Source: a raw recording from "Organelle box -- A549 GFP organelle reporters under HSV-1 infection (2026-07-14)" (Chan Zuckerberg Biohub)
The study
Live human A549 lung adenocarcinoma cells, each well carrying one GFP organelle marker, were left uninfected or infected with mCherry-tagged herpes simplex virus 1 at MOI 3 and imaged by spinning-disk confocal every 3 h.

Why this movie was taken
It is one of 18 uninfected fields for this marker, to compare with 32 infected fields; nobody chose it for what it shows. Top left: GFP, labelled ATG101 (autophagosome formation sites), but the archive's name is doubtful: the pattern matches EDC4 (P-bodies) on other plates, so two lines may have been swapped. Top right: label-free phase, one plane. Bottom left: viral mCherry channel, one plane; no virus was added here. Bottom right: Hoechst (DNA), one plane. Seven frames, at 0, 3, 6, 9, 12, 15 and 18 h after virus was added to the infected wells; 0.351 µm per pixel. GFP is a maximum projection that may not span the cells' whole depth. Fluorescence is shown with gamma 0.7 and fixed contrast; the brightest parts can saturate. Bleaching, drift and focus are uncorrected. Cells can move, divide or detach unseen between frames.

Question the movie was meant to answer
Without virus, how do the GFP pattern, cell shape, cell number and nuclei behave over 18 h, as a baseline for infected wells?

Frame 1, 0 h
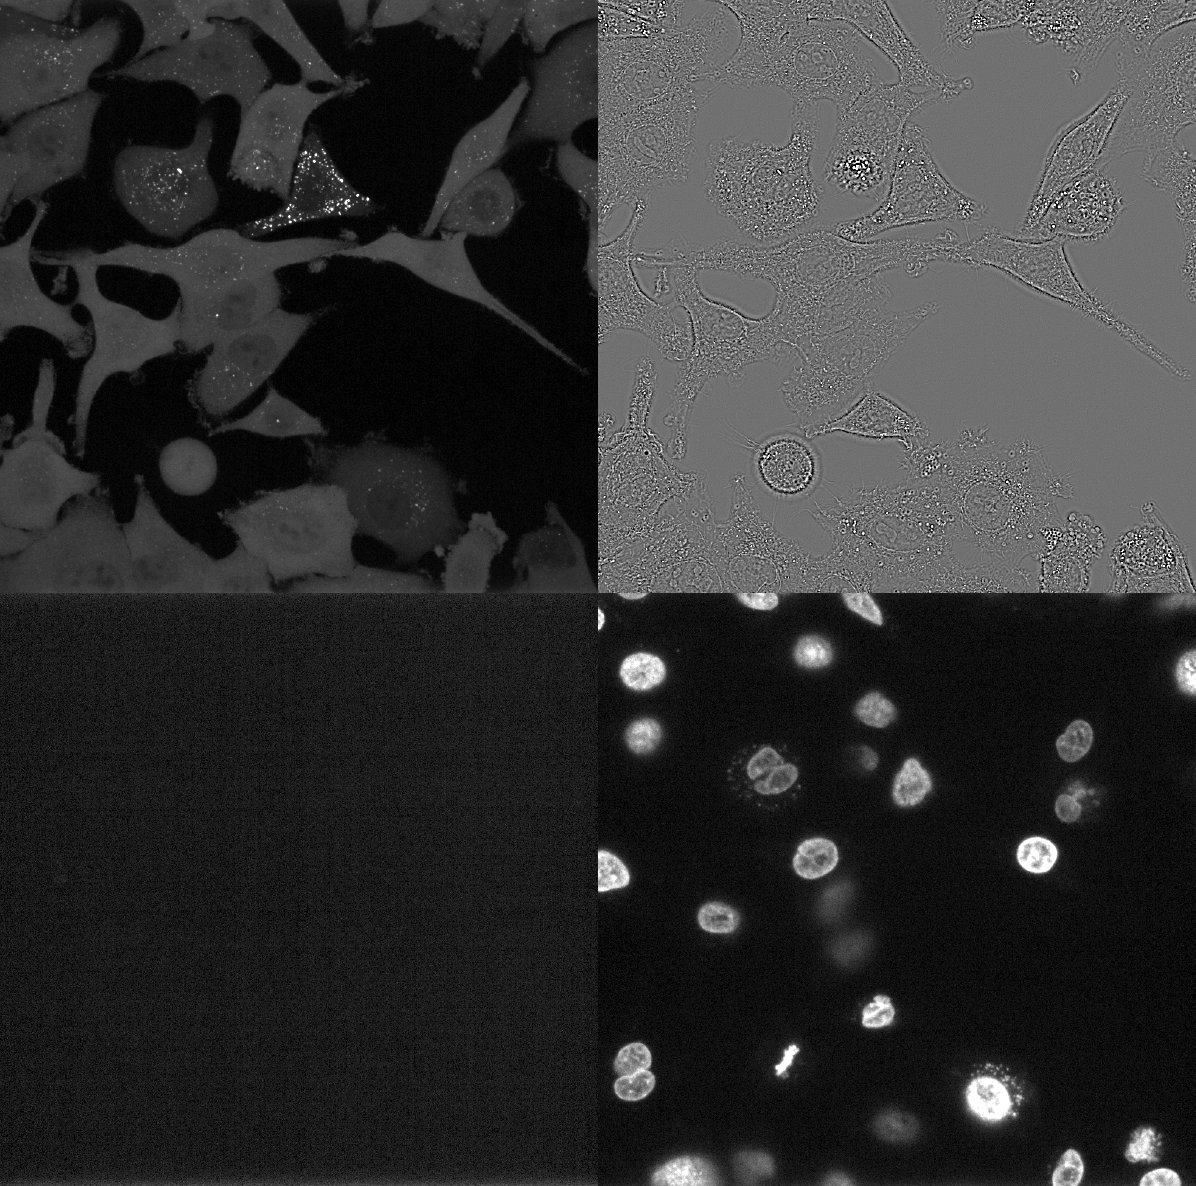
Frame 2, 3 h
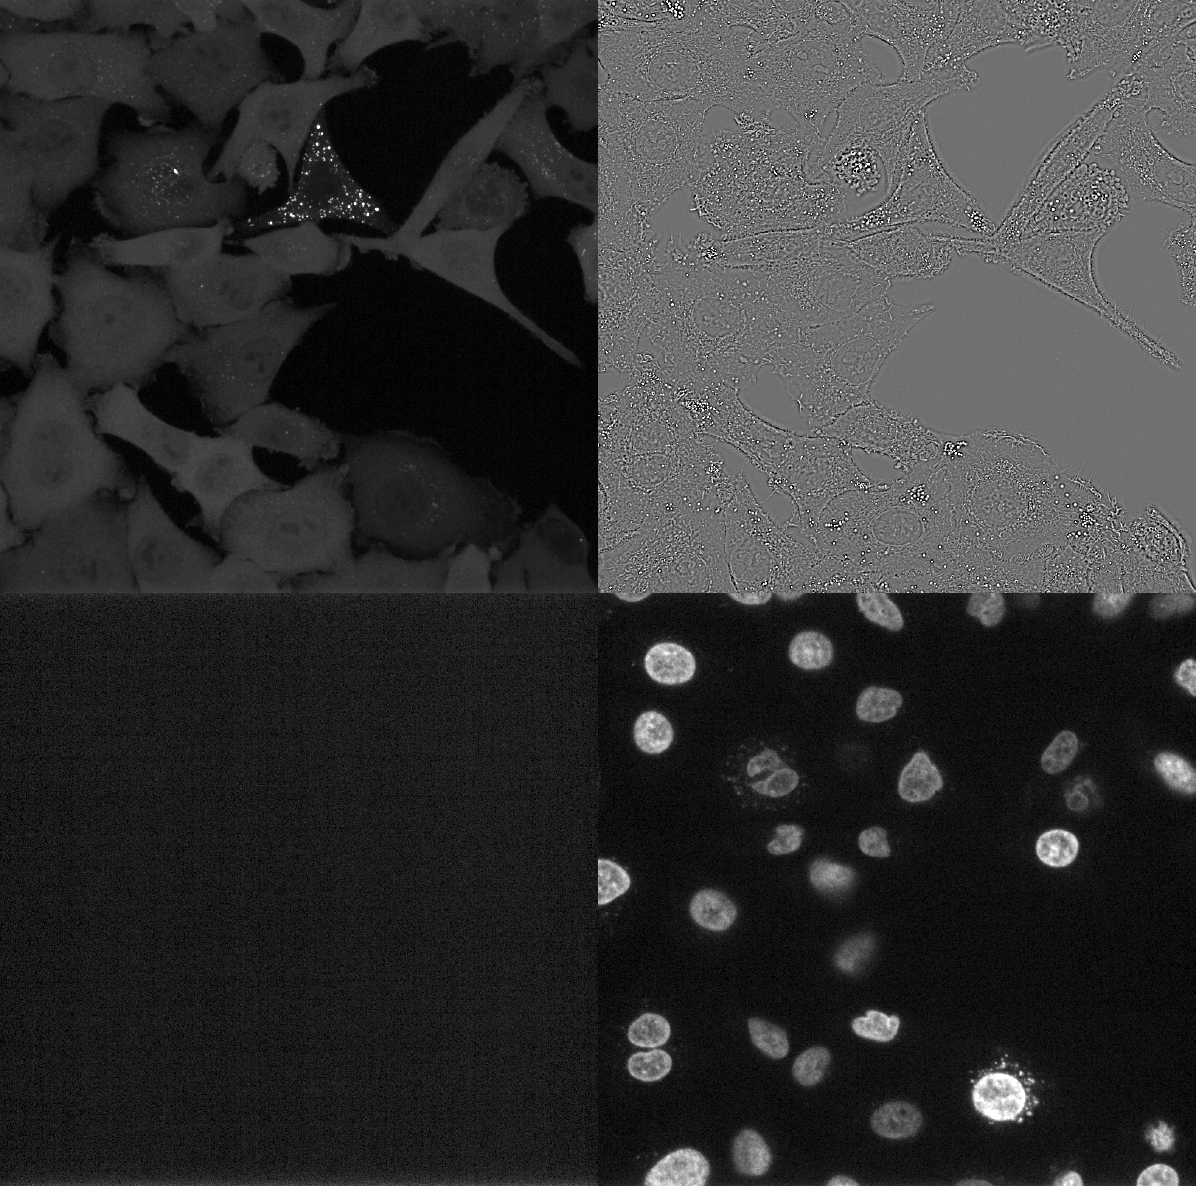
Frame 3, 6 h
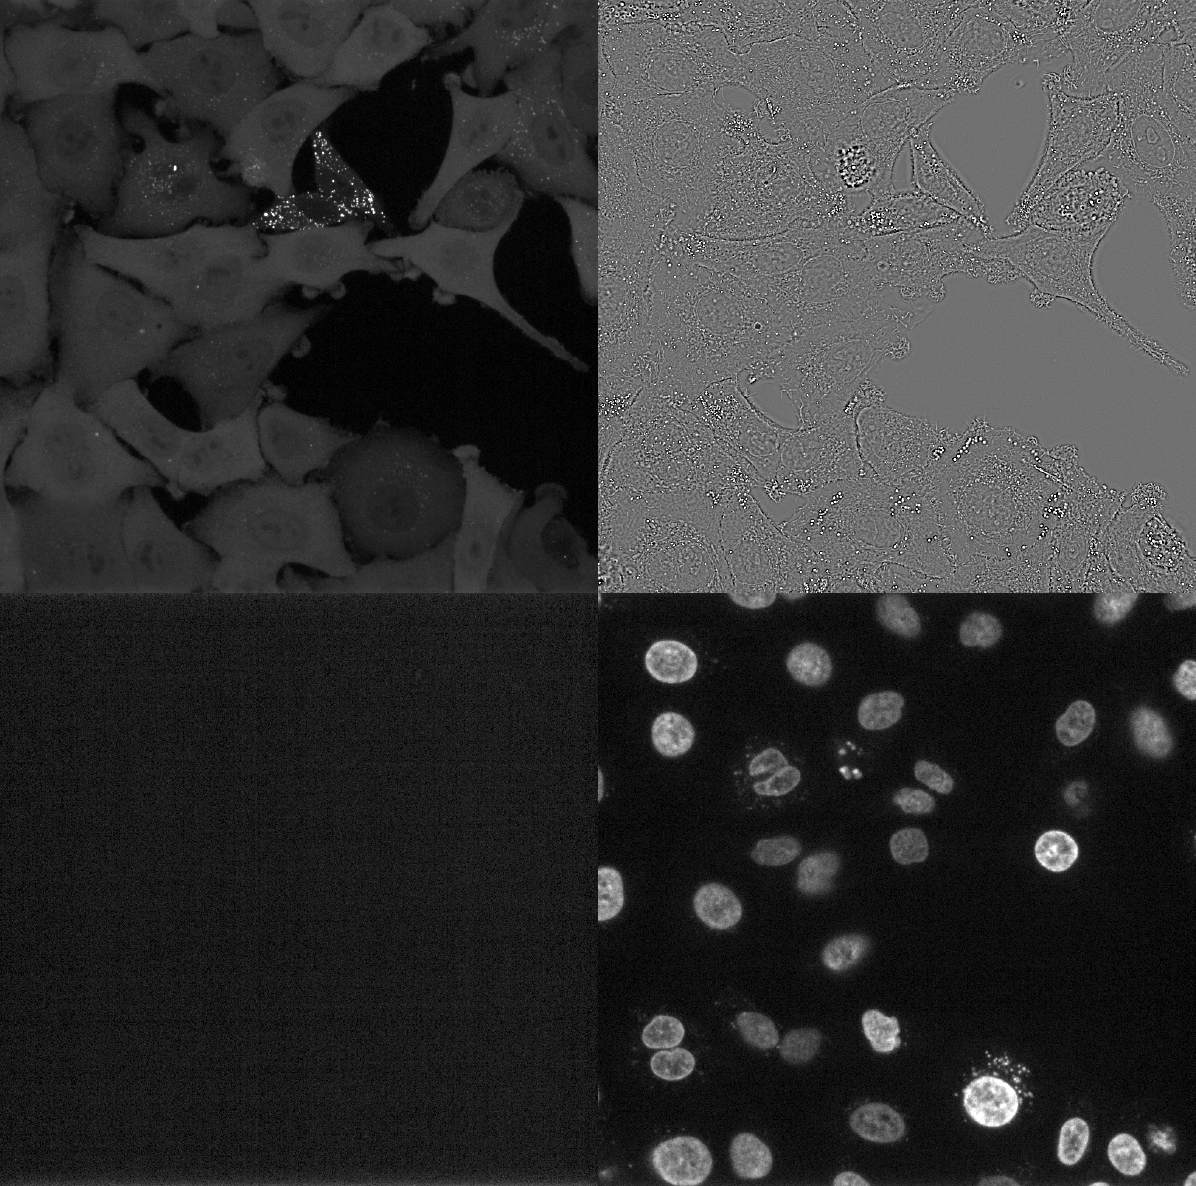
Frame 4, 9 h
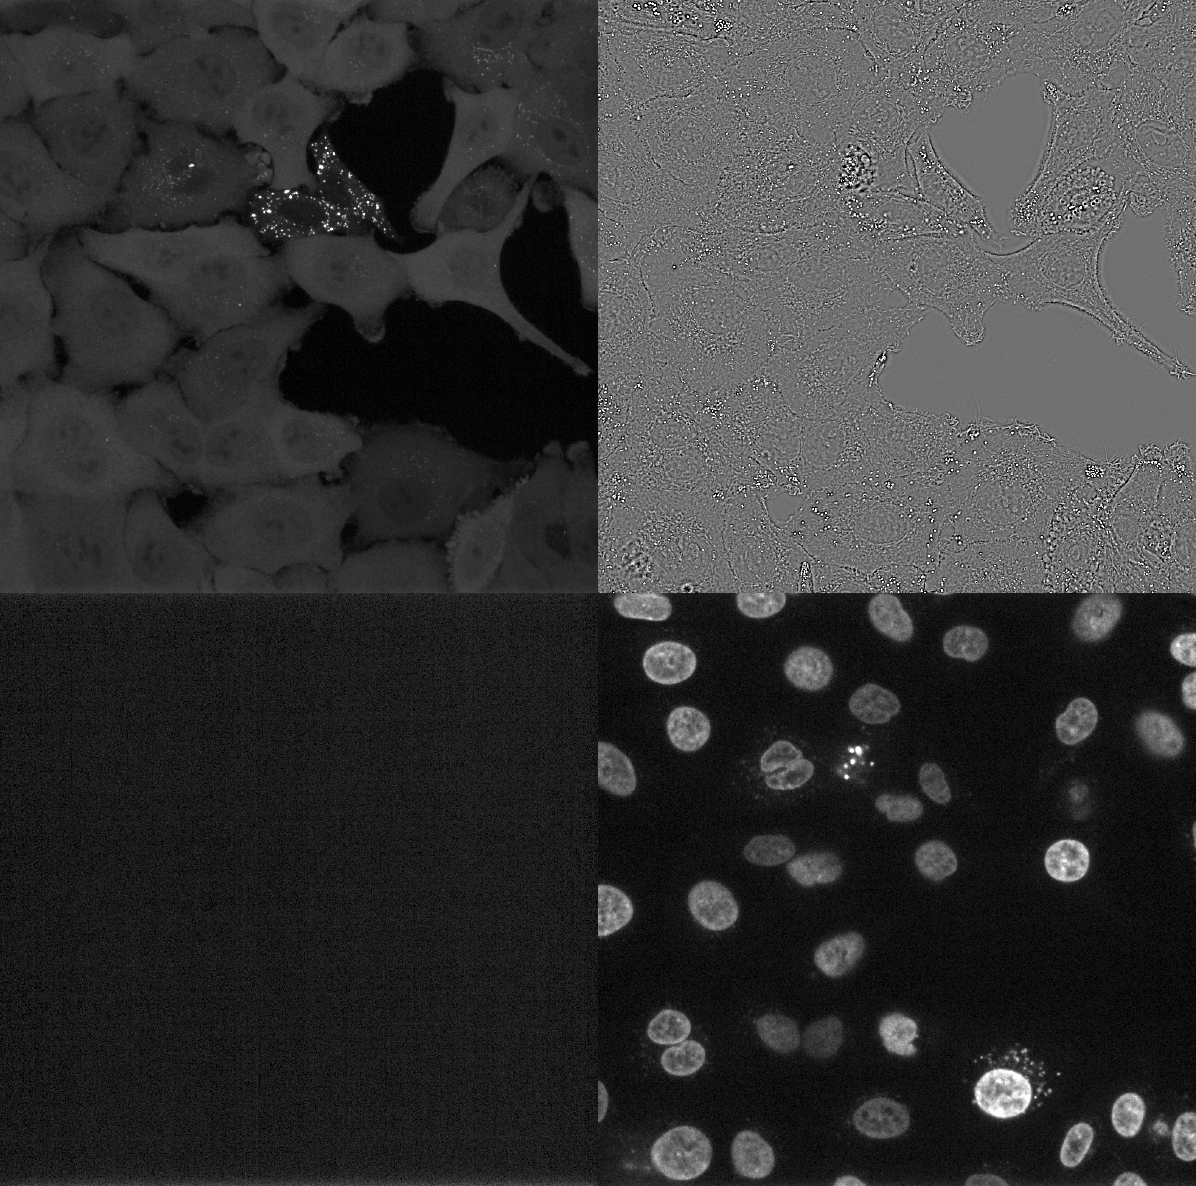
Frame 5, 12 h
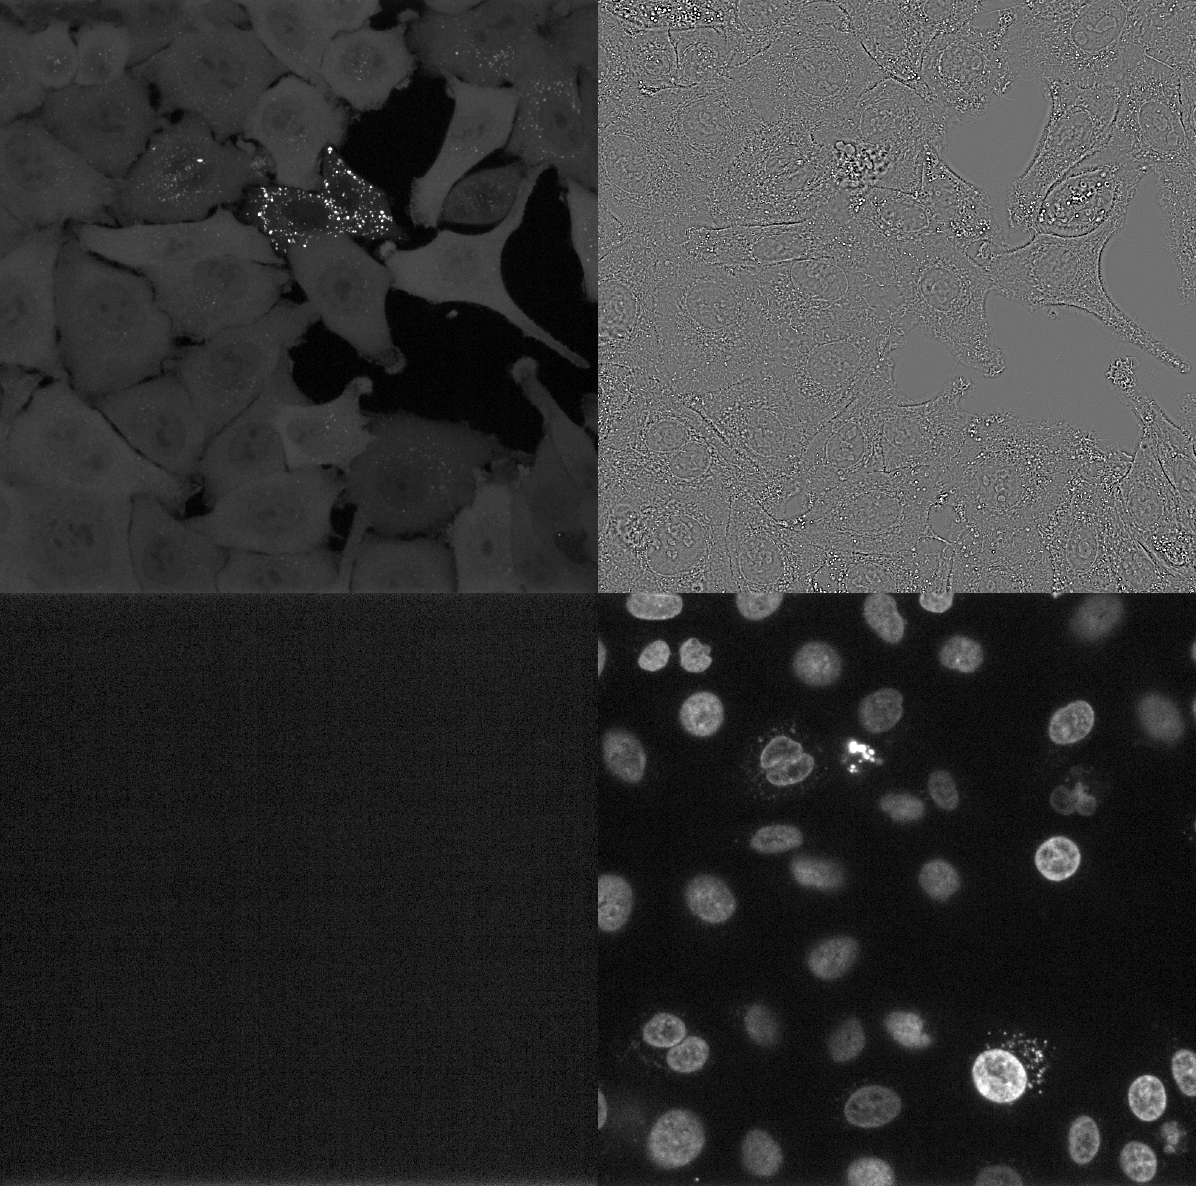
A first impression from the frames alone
A focus-packed GFP state survives division and is present in both daughters, while neighbours lose foci. Seen: the cell is crowded with bright GFP foci at 0 and 3 h, when most other cells lose theirs. By 6 h one large nucleus has become two, both cell bodies are packed, and the state lasts to 18 h. The notes report cytosol about half as bright as neighbours at 6 h. Established: ordinary P-bodies dissolve at mitosis and daughters keep no memory of number (PMC3534667). Inference: the foci may be a non-dissolving condensate or aggregate, loaded vesicles, or a heritable change in tag partitioning. Other daughters seen here are mostly diffuse, so division does not create the state. It is one lineage, and mitosis itself fell between frames.

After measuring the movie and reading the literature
Rare focus-filled cells give focus-filled daughters
In this human lung-cancer reporter line a few cells hold their GFP in many bright dots with a dimmer cytosol, and in three divisions (two clear, one probable) all six daughters looked the same, which fits a variant or contaminating clone but does not prove one.

What was not tested comes first. No packed cell was caught in metaphase or anaphase, and nothing here tests genotype or inheritance beyond one division. "Both daughters are packed" is seen; "the foci survive mitosis" is not.

Among A549 reporter cells with diffuse GFP and faint puncta, one cell of the main movie is crowded with bright foci. Its nucleus becomes two between 3 and 6 h and both daughters stay packed to 18 h. In the other uninfected well, A_3_4 holds three packed cells at 0 h. One with condensed chromatin becomes two packed cells by 3 h. Another probably divides at 15-18 h: one large nucleus is replaced by two small ones, both in packed cells, while the third packed cell remains at the edge. That is 3 of 3 divisions and 6 of 6 daughters. The other two uninfected and two infected fields have none.

The control is now counted. In 30 automatic ordinary division candidates, 0 of 60 daughters were packed. Of 720 linked ordinary cell-steps, none became packed; 23 of 25 packed links stayed packed, and the exceptions are a 0 h ordinary cell and a likely mislink. After 0 h the classes are separated by a gap; at 0 h they are not.

Packed cells have about 0.6 of the neighbours' cytosolic GFP at 6 h and about half in the nuclear area, with similar mean GFP. This resembles redistribution. The loss of neighbours' foci is field-wide between 0 and 3 h, with dimming.

Evidence against stronger readings: focus load is similar before and after division, but changes by 12-18% between frames without division, so passive partition is not shown. P-bodies disappear only around nuclear envelope breakdown and reform in both daughters (PMC3534667), so the prophase-like mother does not prove persistence. A few colocalisation values were slightly above control, while phase texture with a positive control showed none.

Could the processing make it? Maximum projection may stack foci from several depths, lend cytosol from overlapping cells to the nuclear area and miss some depth; saturation underestimates bright foci. None of these explains diffuse neighbours in the same frames. Three-hour sampling does hide mitosis.

The simplest cause, inferred at about 65%, is a pre-existing variant or contaminating clone, since the archive already doubts the line. Nearest opened paper: PMC3534667; multiple inclusions reaching both daughters are also known (PMC1750924). What remains new is a small descriptive case, useful mainly as a warning to count such cells separately in the baseline.

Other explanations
1. Slow reversible state (autophagy, stress, P-body excess): about 18%. For: similar total GFP, dimmer cytosol and nucleus, short film. Against: no conversion in 720 links, and ordinary foci fall at 0-3 h while packed cells stay packed.
2. Non-genetic self-maintaining condensate or aggregate: about 12%. For: both daughters packed, load not visibly lost. Against or undecided: load also shifts without division, so passive partition is not shown, and dissolution with reassembly fits equally. A_3_4's mother with condensed chromatin at 0 h still has foci, but P-bodies vanish only around nuclear envelope breakdown (PMC3534667).
3. Autofluorescent granules, lipid droplets or vesicles: about 4%. Phase texture at foci equals or is below shifted controls (6 h 41.0 vs 43.5±2.4; 12 h 31.6 vs 35.2±2.2), while the same measure rises at visible Hoechst-bright debris (66 vs field median 22). mCherry shows no excess at foci, and that panel responds in infected C_3_12 (99th percentile 49 to 232). Against me: in mean phase, foci at main 6 h were 118.1 vs 112.6±3.4, and Hoechst was slightly high at main 3 h and A_3_4 9 h, within about 1.6 SD. Phase and Hoechst are single planes, so small granules may be missed.
4. Display, projection or repeated-frame artefact: about 1%. Diffuse neighbours share the same frames and processing.

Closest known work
PMC3534667 (opened, passages), nearest: GFP-Dcp1a in U2OS filmed every 6 min. P-bodies vanish around nuclear envelope breakdown and reform in both daughters; numbers do not correlate with the mother's. Same: GFP foci followed through division and present in both daughters. Differs: few foci per cell, no focus-rich class. What is left as new is only a rare focus-rich class whose daughters, 6 of 6, are also focus-rich.
PMC1750924 (opened, passages): polyglutamine in HEK293; an aggresome goes to one daughter, and a cell with multiple inclusions passes them to both after about 510 min delay with abnormal daughters. Differs: overexpressed toxic protein; here the daughters spread.
PMC12346671, PMC10964699 (abstracts only): false positives and random integration in knock-in work; a route to a variant clone, no such pattern reported there.

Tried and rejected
Conservation of focus load as proof of passive partition: dropped, because non-division intervals vary as much or more. Focus width: about 0.9-1.07 px packed and 0.99-1.10 ordinary, at the resolution limit, uninformative. Region threshold alone: also caught ordinary cells at 0 h and one false region in infected C_3_12 at 18 h with a single spot. Granule colocalisation: no consistent excess, now with a positive control for phase and a working mCherry panel. Literature searches on P-body inheritance, heritable condensates, tagging heterogeneity, aggregate partitioning and ATG101 puncta found no matching report.
Not possible here: genotyping, sorting, minute-scale mitosis, and the other uninfected fields (only four, including the main one, were available).

